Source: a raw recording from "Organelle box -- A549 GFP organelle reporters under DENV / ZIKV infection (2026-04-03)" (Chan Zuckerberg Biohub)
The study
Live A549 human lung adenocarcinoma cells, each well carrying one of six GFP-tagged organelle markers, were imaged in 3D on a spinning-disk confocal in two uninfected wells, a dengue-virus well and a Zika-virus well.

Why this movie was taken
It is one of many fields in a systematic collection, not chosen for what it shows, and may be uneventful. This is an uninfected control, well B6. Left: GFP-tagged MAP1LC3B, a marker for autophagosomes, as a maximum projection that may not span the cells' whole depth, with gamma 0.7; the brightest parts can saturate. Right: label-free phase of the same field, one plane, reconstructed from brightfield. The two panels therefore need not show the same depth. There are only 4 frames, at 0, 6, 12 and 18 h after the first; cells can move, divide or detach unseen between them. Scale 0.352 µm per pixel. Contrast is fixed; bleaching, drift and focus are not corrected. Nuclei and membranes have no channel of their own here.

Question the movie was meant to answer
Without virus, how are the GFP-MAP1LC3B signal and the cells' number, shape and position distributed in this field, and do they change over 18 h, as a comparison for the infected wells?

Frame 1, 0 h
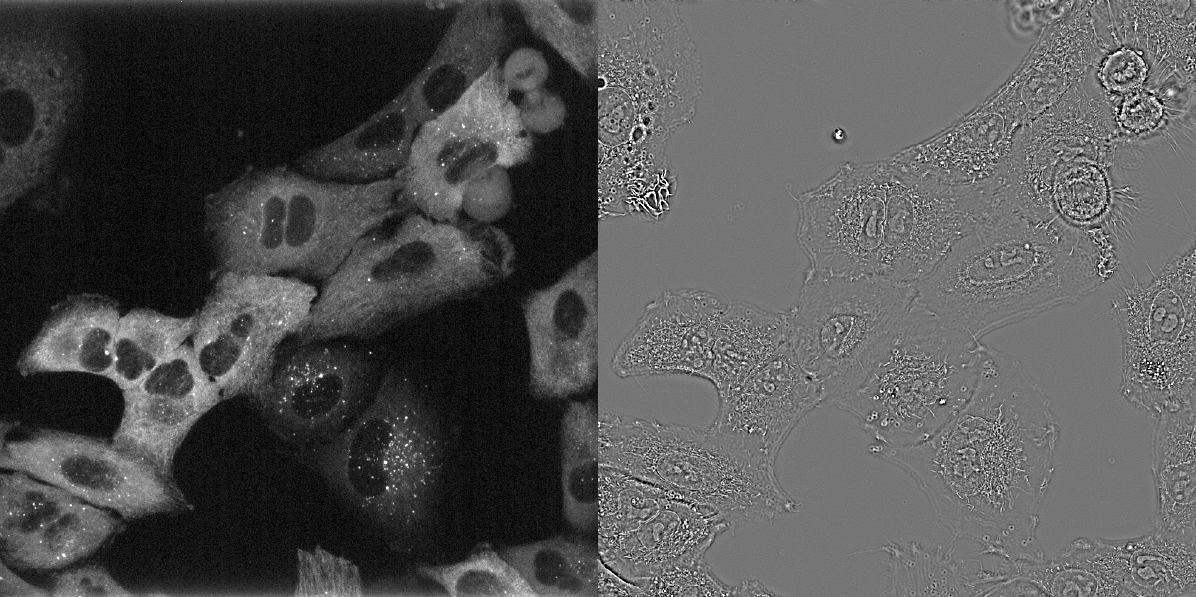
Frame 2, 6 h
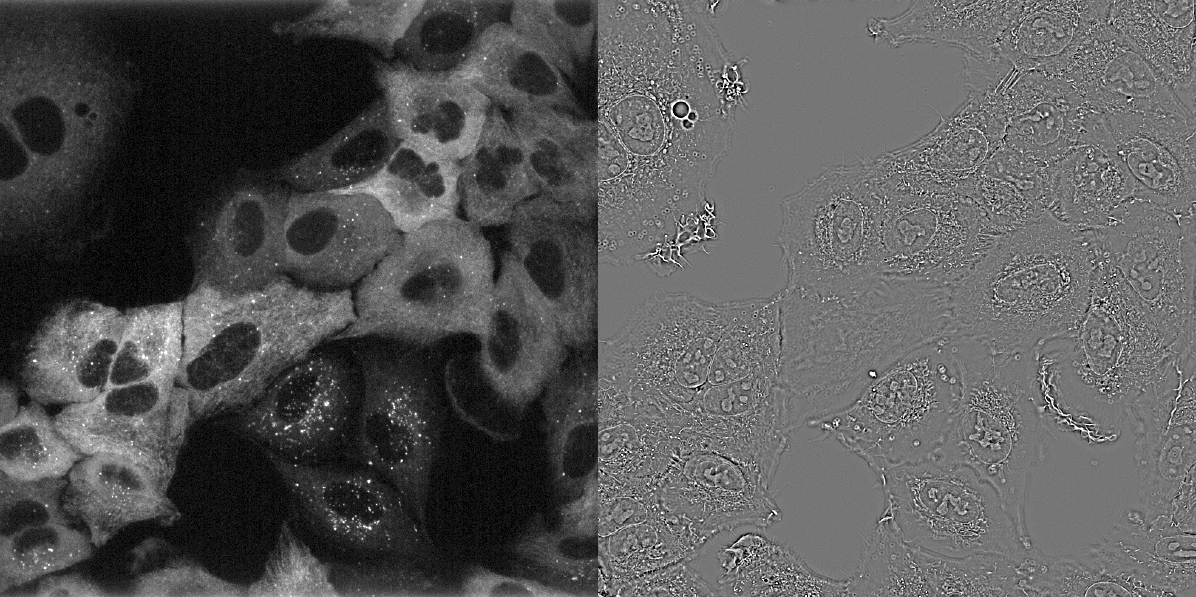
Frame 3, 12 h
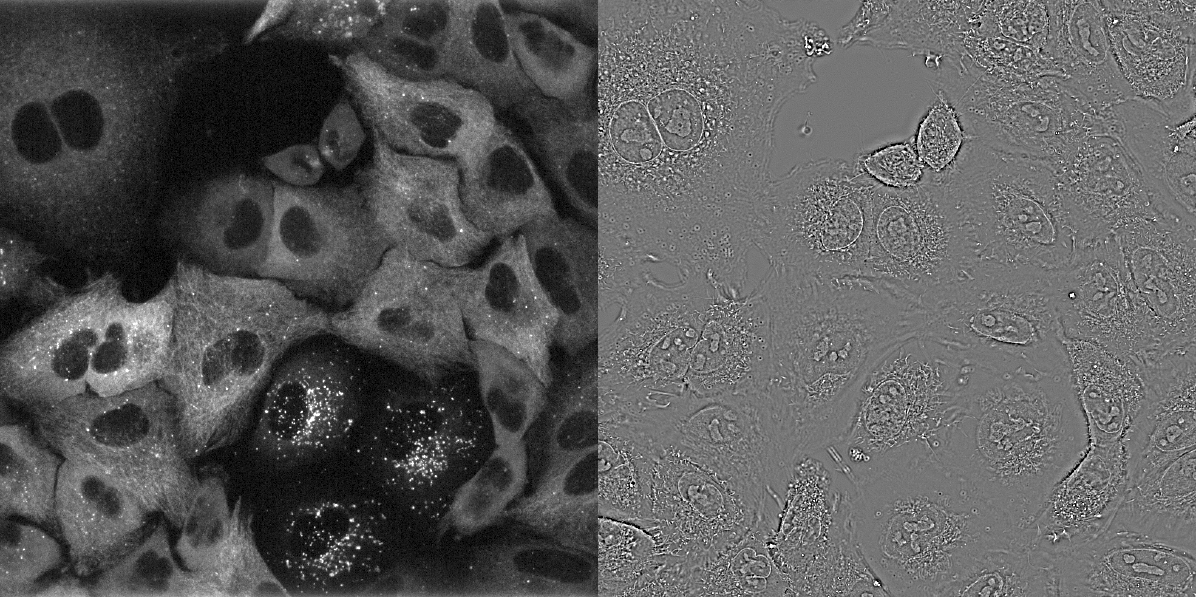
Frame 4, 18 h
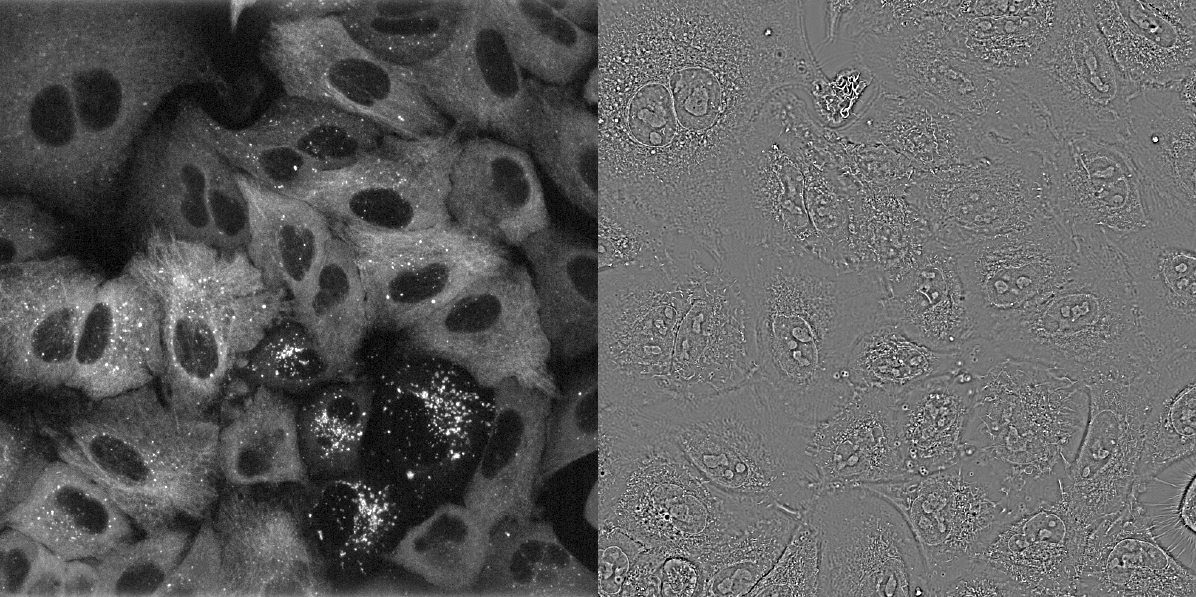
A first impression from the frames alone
A local, probably clonal LC3 state: the cytosolic pool falls while perinuclear puncta accumulate. Seen: these cells stay neighbours for 18 h and increase in number without visibly converting adjacent cells. Their puncta become denser and brighter up to 12 h, and by 18 h the largest has almost no cytosolic signal. Nearby cells keep theirs, so general bleaching does not explain it. Inference: soluble reporter may move onto membranes or into aggregates and stay there through division. Alternatives are silencing of the reporter with long-lived puncta left behind, blocked lysosomal clearance, or autofluorescent lysosomes made visible by low expression. The phase image is coarsely granular around these nuclei, which fits real organelles but does not prove it. A stable two-state reporter would matter for the infected wells, where it could pass for a viral effect.

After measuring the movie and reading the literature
Dim neighbouring cells gather LC3 into bright dots
In an uninfected dish, two dim neighbouring lung cancer cells appear to become four over 18 hours while their fluorescent autophagy marker (GFP-LC3) builds up in bright dots, and in one of the two families the faint background haze of the marker almost disappears.

Which parts fail comes first. The loss of soluble marker is seen in one of two families here and in none of six dim cells or groups followed elsewhere. Descent cannot be tested at 6 h intervals, and no mechanism can be tested with one GFP projection.

A few cells in this uninfected field carry much less soluble GFP-LC3 than their neighbours and a crowd of bright dots beside the nucleus. They number two at 0 h, three at 6 and 12 h and four at 18 h. By position they form two families: the upper-left cell (A) appears as two small cells at 18 h, the lower-right cell (B) as two by 6 h. A's dot signal at 12 h nearly equals the sum in its two presumed daughters (342k against 327k), as division would give.

Dot signal rises in both families, 4.9-fold in B and 3.7-fold in A, where it levels off at 12 h. In B the soluble haze falls from about 36 above background to 5-9, after rising slightly in total at 6 h; the result survives changes of background and outline. In A it does not fall steadily. Neighbours stay bright, so bleaching is not the cause, and bright cytosol does not hide equal injected dots. A projection can still distort totals if cells change thickness.

Five of six dim cells or groups picked by eye in the other movies gain dots, some unsteadily. The sixth, in the same well, loses nearly all of its dots while dimming. Across whole fields dimness and dots are only weakly related. Low expression is therefore not enough to explain the dots, and dim cells do not share one fate.

The likeliest account is ordinary variation: some low-expressing cells accumulate LC3-positive structures, and with little reporter to begin with the soluble pool can be visibly drawn down. Slower clearance or aggregation is a serious rival. Family totals rise, which counts against simple leftover dots after silencing, but B's total per cell falls, so silencing is not excluded.

No paper accompanies the record. A soluble-to-dot shift is described for EGFP-LC3 in starved HeLa cells (PMC2843706), and LC3 dots can form without lipidation when autophagy is impaired (PMC6625982). My searches found no report of an inherited LC3 state, but two presumed families in one field cannot establish one. The practical value is cautionary: uninfected cells can show a dim, punctate pattern that should not be read as viral.

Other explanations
(1) Reduced clearance, or p62/LC3 aggregates, in these cells: about 0.2. For: dots build up and stay GFP-bright. Against: cells look intact in phase and seem to divide. Untested.

(2) Reporter silenced, with the remaining pool left in long-lived dots: about 0.1. For: B's diffuse signal nearly vanishes and its projected total per cell falls from 1.0M to about 0.71M. Against: dots grow about 5-fold and lineage totals rise (B 1.00M to 1.41M, A 0.63M to 1.01M; also with shrunk outlines). Projection totals are not true mass, so this is not excluded.

(3) Autofluorescent lysosomes: about 0.07. Against: several-fold growth in 18 h, and the giant dim cell has few spots (0.02-0.55 per px). That cell is an imperfect control: its diffuse level (73-100) exceeds that of most A and B cells. No empty channel.

(4) Depth, shape or focus change as the whole cause: about 0.03. Neighbours stay bright and nuclei are in focus in phase, but depth may add to B's dimming.

(Separate question, overlapping with all the above) At least one extra dim cell is an immigrant or a converted neighbour: about 0.15. The 6 h gaps leave it open.

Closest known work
Nearest: PMC2843706 (passages opened). EGFP-LC3 in HeLa and COS-7; autophagy induction visibly lowers soluble EGFP-LC3 relative to puncta (HeLa, starvation, Fig. 6). Same: soluble-to-puncta shift. Differs: starved, other cell lines, hours, no lineages. Left as new: only that it occurs unprovoked in one probable A549 family over 18 h.

PMC6625982 (passages opened): LC3-positive structures enlarge when autophagy is impaired, and unlipidated LC3 joins p62 aggregates. Same: puncta need not mean flux. Differs: knockouts/knockdowns, no lineages.

PMC9385206 (passages opened): on starvation mGFP-LC3B level drops and puncta rise then plateau; GFP is degraded in lysosomes. Differs: HeLa, starved, no lineages.

Not opened, abstracts only: PMC11731705 (single-cell LC3 time-lapse in M. tuberculosis infection); PMC6039982 (A549 pedigrees under a toxin, no LC3); PMC11754400 (subpopulations by autophagic flux, small-cell lung cancer).

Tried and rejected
The rule 'dim areas have more puncta' was tested by tiles in six movies. It holds by quartile in the main field (13.5 vs 7.2 at 18 h), A6 field 1 late, and DENV late, but not in B6 field 5 (3.6 vs 5.6), and rank correlation is weak and mostly positive. Rejected as general. A general rise of puncta with time was also rejected: spots per foreground px rise in main, A6 field 4, DENV and ZIKV, but fall in B6 field 5 (5.18 to 4.21) and end lower in A6 field 1 (4.72 to 4.05). A virus-specific reading was rejected because the pattern is in uninfected wells. Boxes on cells with GFP-filled nuclei overlapped neighbours and gave inconsistent spots (0.12-2.91 per px), so they are not used. Nuclear areas were not measured.

